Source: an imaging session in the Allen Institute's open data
# When a mouse quits its task, visual cortex follows the eye and the legs

Twenty-six minutes into an hour of visual testing, this mouse stopped working. It had reported 83 of 110 picture changes. It reported none of the next 180. At about that moment, six neurons in its primary visual cortex that had been almost silent began to answer the pictures.

They look like cells released by a loss of motivation, but much of the explanation was simpler. The mouse had begun to let its eye wander by a few degrees, and these cells respond mainly when the eye is turned to one side. The rest of the session points the same way. Eye position helped decide which cells answered, eye movements made an old picture look new, and running strengthened the response. Beyond these, whether the animal was doing the task added little that could be measured.

## The circuit and the experiment

Excitatory neurons in layer 2/3 of primary visual cortex (V1) each view a small patch of the retina and pass what they find to higher visual areas. Here 149 of them were imaged together, 175 µm deep, in a seven-month-old female mouse. The cells made GCaMP6f, a protein that brightens when they fire. Percent responses below are changes in that brightness. "Activity" means the summed size of the cells' calcium events, a rough stand-in for bursts of spikes. The neuropil, the mesh of axons and dendrites between the cell bodies, gave a second signal that pools many neurons. It was subtracted from single-cell percent responses.

The mouse was head-fixed on a running disc. One of eight natural pictures flashed for 250 ms every 750 ms, and licking when the picture changed earned water. Licking too early postponed the change. About 4% of flashes were omitted. The animal had trained on other pictures, and this was its third session with these. Five minutes of grey screen came before and after the task, and a short film ended the session.

Eye angles are estimated from the size of the eye and may be too small. Ranges in parentheses are 95% confidence intervals. Every measurement comes from this one session.

## A few cells carry each picture

An average flash drew a calcium event from only about two of the 149 cells. About 100 cells showed some preference among the pictures, but only 33, called picture cells here, had a mean response above 2% to their best one. They typically reached half their peak 130 ms after it appeared. They were very selective: the second-best picture gave a median 15% of the best response.

Only four cells fired on about half or more of the flashes of their best picture. Those four alone identified the picture on 47% of held-out flashes, against 57% for all the others, 67% for the whole population and 12.5% by chance. Sparse, selective responses are typical of excitatory cells in this task, and they become sparser with familiarity (Garrett et al., 2020). A likely cause is strong inhibition that lets a cell fire only when the image closely fits its inputs. Such a cell should be sensitive to small shifts of the image.

## Eye position switches cells on and off

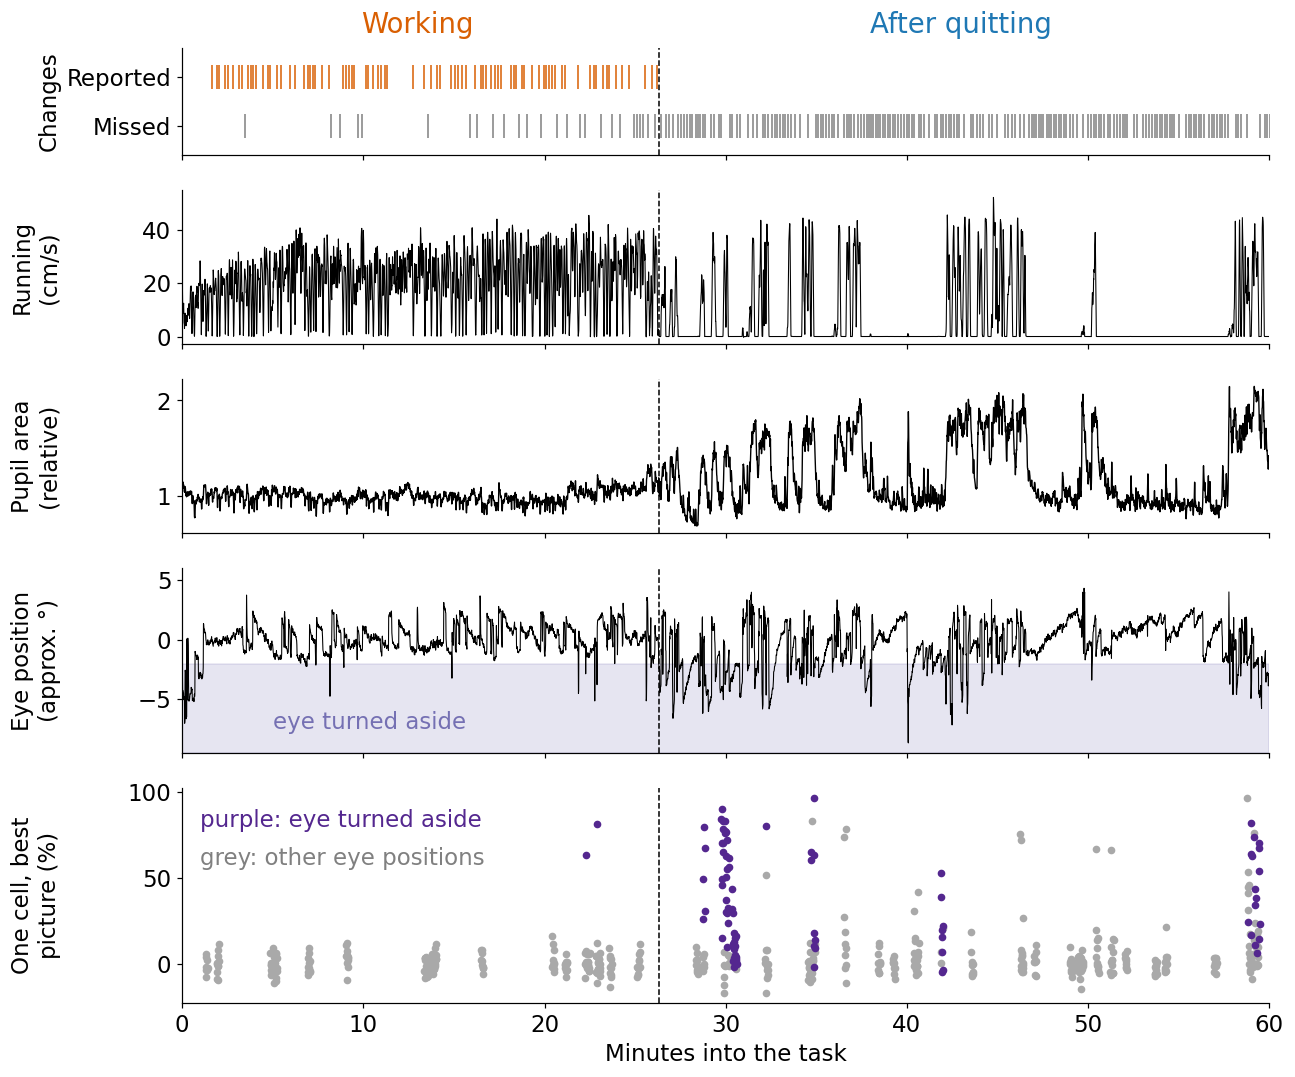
The figure follows the hour, with the last reported change marked by a dashed line. While working, the mouse ran during 79% of flashes, with a small, steady pupil and a fairly steady eye. It was an eager performer and also licked at 6 of 14 sham changes, when a change was due but the picture stayed the same. After earning 0.6 ml of water it quit, perhaps sated. It still touched the spout in 96 brief bouts, mostly while running, but never in answer to a change. It now ran during only 20% of flashes, and the pupil widened in these runs to 1.7 times its area during working runs. Stable arousal during good performance and unstable arousal outside it are known from other tasks (Hulsey et al., 2024).

The eye loosened too. It was turned more than 2° to one particular side on 5% of flashes during work, mostly in the first minute and a half, and on 20% afterwards. The cell in the bottom row gave just two large responses while the mouse worked. They came on the only two flashes of its picture that caught the eye turned aside.

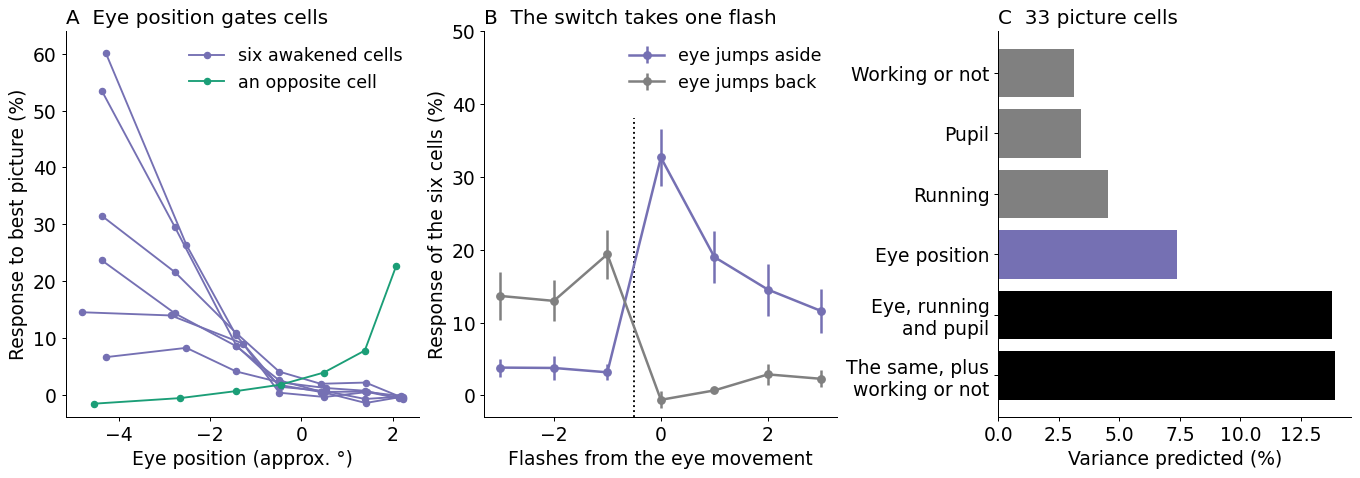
Six picture cells more than tripled their response after the mouse quit, from 1.1% to 8.5% on average. All six preferred the same eye position, some much more strongly than others (panel A). They averaged 24% with the eye turned aside and 1.4% with it centred. When the eye jumped aside between two flashes of the same picture, their response rose from 3% to 33% in a single flash. When it jumped back, the response fell from 19% to zero (panel B).

Drift of the imaging plane does not fit such fast, reversible switching, and the resting brightness of these cells changed by no more than about 2.5%. The turned eye without a picture did little. All six also responded on the rare occasions when the eye turned aside during work.

Eye position accounts for between about half and nine-tenths of the rise after quitting, depending on the landmark used to track the eye. Arousal probably contributed as well. A wide pupil without the turned eye left the cells nearly silent, but with the eye turned they responded about twice as strongly when the pupil was wide as when it was small. Even with the eye less than 1° to their side, they averaged 0.3% before quitting and 1.5% after.

The effect reached well beyond these six. In 17 of the 33 picture cells, eye position improved the prediction of held-out responses after allowing for running, pupil, licking, brain motion and time. Some preferred the opposite direction. Across the 33 cells, eye position predicted 7.4% of the flash-to-flash variance, running 4.6% and pupil size 3.4% (panel C). The eye owed its lead to the six awakened cells; among the rest, running predicted slightly more. Together the three predicted 13.8%. Adding whether the mouse was working raised this to 13.9%. Most of the variance remains unexplained.

The probable mechanism is geometric. Turning the eye slides the picture across a cell's receptive field and brings an effective edge or texture into it, and the firing threshold makes the transition steep. Receptive fields were not mapped, so an internal eye-position signal that scales visual responses remains possible. Two other cells lost most of their response over the session. One had largely faded before the mouse quit, through slow habituation or a drift out of focus.

## Three distant cells act as a team

Most cells varied independently. Once the response to each picture was allowed for, the average pair had a flash-to-flash correlation of about 0.01. Picture cells that preferred the same picture averaged 0.10 on flashes of that picture.

Three of the six awakened cells stood far outside this range. They preferred the same picture, and their responses correlated at 0.66 to 0.73. They lay roughly 170 to 390 µm apart, too far for light from one to contaminate another. A shared taste in eye position accounts for part of the link. With eye position, eye movement, running and pupil allowed for, the correlations were still 0.36 to 0.49.

The remainder may reflect common input or mutual excitation among cells tuned to the same feature. It could also come from eye shifts too fine for the camera. In either case, some of what looks like a cell assembly is assembled by the eye.

## Saccades drive cells without a picture

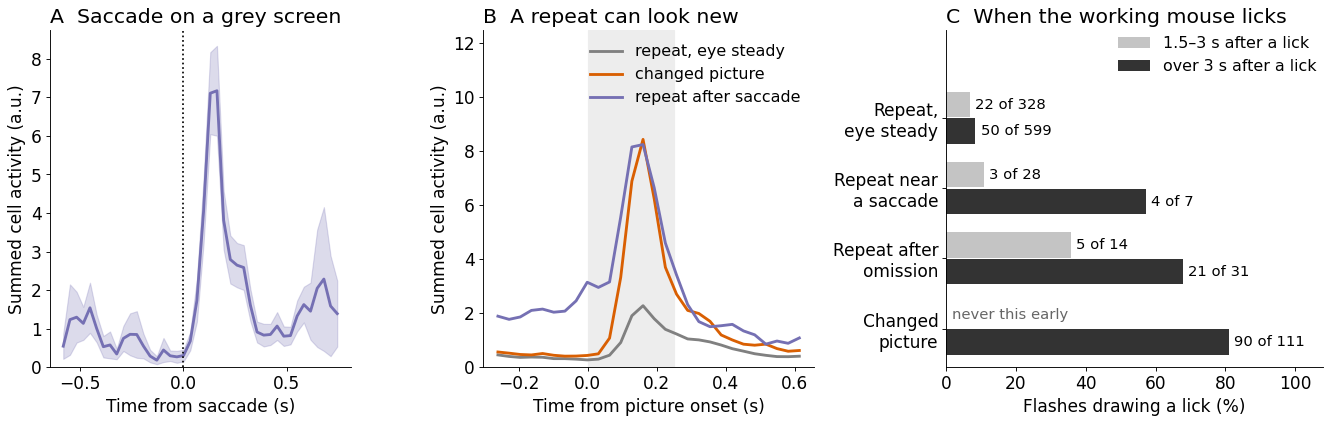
Saccades, the quick jumps of the eye, had a median size of about 3.5°. They occurred 3.6 times a minute during work and 5.8 times a minute afterwards. They drove the cortex even with no picture present. After 34 saccades on the long grey screens, activity rose about sixfold and peaked near 150 ms (panel A). Two cells supplied more than half of that burst, but the neuropil also brightened after 32 of the 34.

Ten cells responded with some regularity to saccades made on grey, including the gaps between flashes. Two were picture cells, as many as chance would give. Seven preferred one direction, four one way and three the other. One fired after 77% of saccades in one direction and 33% in the other. Another, with the reverse preference, fired after 35% and 3%.

Mouse V1 is known to receive a non-visual, direction-specific saccade signal from the pulvinar nucleus of the thalamus (Miura and Scanziani, 2022). That input is the likely source. This session cannot exclude a visual contribution, because the screen's edges still move on the retina.

## A saccade makes an old picture look new

A changed picture evoked about 2.5 times the activity of a repeated one. Most of the excess was gone by the second flash. This is the usual adaptation seen in the task, and it has been proposed as the memory that the task requires: synapses used by the old picture are depressed, so a new picture stands out (Hu et al., 2021).

A memory of that kind is tied to the retina, and moving the eye should partly erase it. The cells behaved that way. On 149 occasions a saccade fell in the grey gap before a repeated picture. That repeat evoked 3.1 times (2.6–3.5) the activity of a repeat seen with a steady eye in the same behavioural state (panel B). Part of this was the saccade's own burst. With the burst subtracted, the response was still at least doubled. The boost shrank to 1.5 times on the next flash and 1.2 on the one after.

The extra activity carried the picture's identity. Half came from the 14% of cells that preferred the picture on the screen. The boost was present in a stationary mouse, while abrupt changes of running speed without a saccade produced none (0.96 times).

One result complicates the account. Saccades that landed at the eye's usual central position raised cell activity only 1.8 times and did not measurably raise the neuropil response. Perhaps the usual view stays adapted through brief excursions. Perhaps the off-centre views are simply more effective for this patch of cortex.

Whether saccades also fool the mouse is unresolved (panel C). While working, it licked after 81% of changes, counting a few free rewards and borderline licks, and after 7% of steady repeats. It licked after only 2 of 15 repeats that followed a saccade in the gap. But 14 of these came within three seconds of an earlier lick, when the task never presents a change. Counting saccades over a wider interval, it licked after 3 of 28 such early repeats and 4 of 7 later ones.

Omissions clearly did fool it. No cell responded reliably to the missing flash, but the next picture drew a lick on 26 of 45 occasions, or 58%. During work that picture evoked about 1.7 times the usual activity, roughly half as much as a real change. Licks after omissions are known in this task and fit the idea that depressed synapses partly recover during the longer gap (Hu et al., 2021).

## Running raises the gain, with or without the task

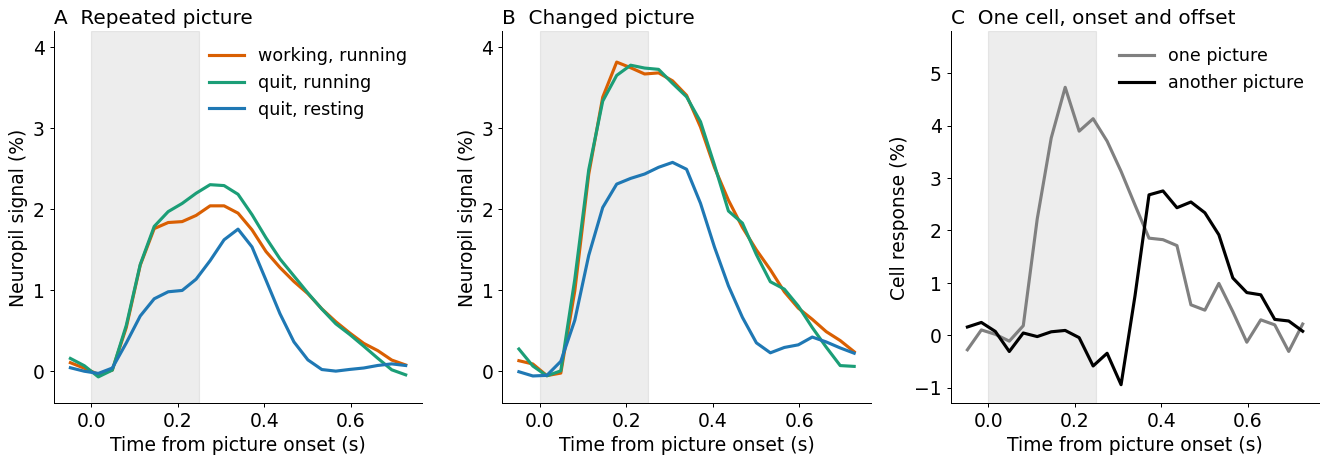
Across the whole of each period, changes evoked 1.4 times as much activity during work as after quitting. That resembles an effect of attention, but it disappeared when running was matched. In panels A and B, the neuropil responses of the running mouse nearly coincide whether or not it was working. The mouse quit only once, so this also compares early with late in the hour.

The early neuropil response to a repeat was 1.8% during working runs and 1.9% during later runs, despite the much wider pupil. It was 1.3% when the mouse stood still with a wide pupil and about 1.0% when it rested with a small one. Changes roughly doubled the response in every one of these states.

Reported changes evoked 1.01 times (0.87–1.15) the neuropil response of the 23 changes that the mouse ignored while running after it quit. In cell bodies the ratio was 0.91, with a wide range (0.65–1.4). Within the working period, reported changes drew 1.4 times (1.0–1.9) the cell activity of missed changes to the same picture, so weak V1 responses may have played a part in those earlier misses.

Picture identity survived quitting. A readout fitted to the working period identified 78% of held-out pictures during working runs and 84% during later runs. It identified only 47% at rest. The mouse thus ignored changes at times when this patch of V1 was representing the pictures as well as ever. That failure to respond probably arose downstream.

Cell bodies followed running less uniformly than the neuropil did. After quitting, and leaving out the turned-eye flashes, 23 of 33 picture cells responded more during running, and the median ratio across all 33 was 1.8. But total activity on repeats was as high in the still, wide-pupilled mouse as in the running one, largely because saccades were most frequent then. With the eye steady, running raised that total only 10 to 30% above rest. Locomotion is known to raise V1 responses. Neuromodulation and local interneurons are the usual explanations, although simple release from inhibition does not fit all the evidence (Pakan et al., 2016).

## Rest and picture offset bring late responses

Rest changed the shape of the response as well as its size. The resting neuropil rose in two steps, and the second peaked about 340 ms after picture onset (panel A). That late step measured 0.6% at rest and 0.1% during running.

The resting neuropil also fluctuated more at 2–5 Hz, beyond its average response to each flash, though without a distinct rhythm. This built up over about a minute. Power in that band was 1.6 times the working level in the first half-minute after a run and 2.8 times in the second. In the six rests that lasted longer, it levelled off near 3.8 times. The pupil had nearly finished shrinking within the first half-minute or so, so the circuit kept changing after the pupil had settled. A plausible mechanism is a gradual slide of thalamus and cortex into a drowsy, synchronised mode, in which a flash is followed by inhibition and then a rebound. The second step could also be a stronger response to the picture's disappearance.

Ten cells did respond clearly to that disappearance, rising about 40 to 140 ms after the picture ended. They were selective about which picture had ended. Three of them answered the onset of one picture and the offset of another (panel C). This is what a cell sensitive to local brightening or darkening should do, because removing a dark patch resembles presenting a bright one. The grey gap between flashes thus holds a brief trace of the picture just seen.

## A film hands the lead to other cells

The quietness of most cells partly reflected what they were shown. On the opening grey screen, with the mouse running almost constantly, the average cell produced 0.3 events a minute. The rate was 1.3 during work, 1.5 after quitting and 0.9 on the closing grey screen. The film raised it to 2.9, although the pupil was also at its widest then and the eye was turned aside two-thirds of the time.

Forty cells followed the film reliably across its ten repeats. Only five of them were picture cells, no more than chance would give. The four leading picture cells had supplied 23% of all activity during the task, and they supplied 1% during the film.

The probable reason is the same selectivity that made eye position matter. Eight still pictures offer each receptive field only eight patterns, and a film offers hundreds. A small turn of the eye offers eight more. In this mouse such a turn, probably helped by arousal, brought silent cells into action and imitated a change of mind in the cortex.

## Other work cited

Garrett et al., 2020, eLife (PMC7043888). Hu et al., 2021, PLoS Computational Biology (PMC8480767). Hulsey et al., 2024, Cell Reports (PMC11016285). Miura and Scanziani, 2022, Nature (PMC9534749). Pakan et al., 2016, eLife (PMC5030095).

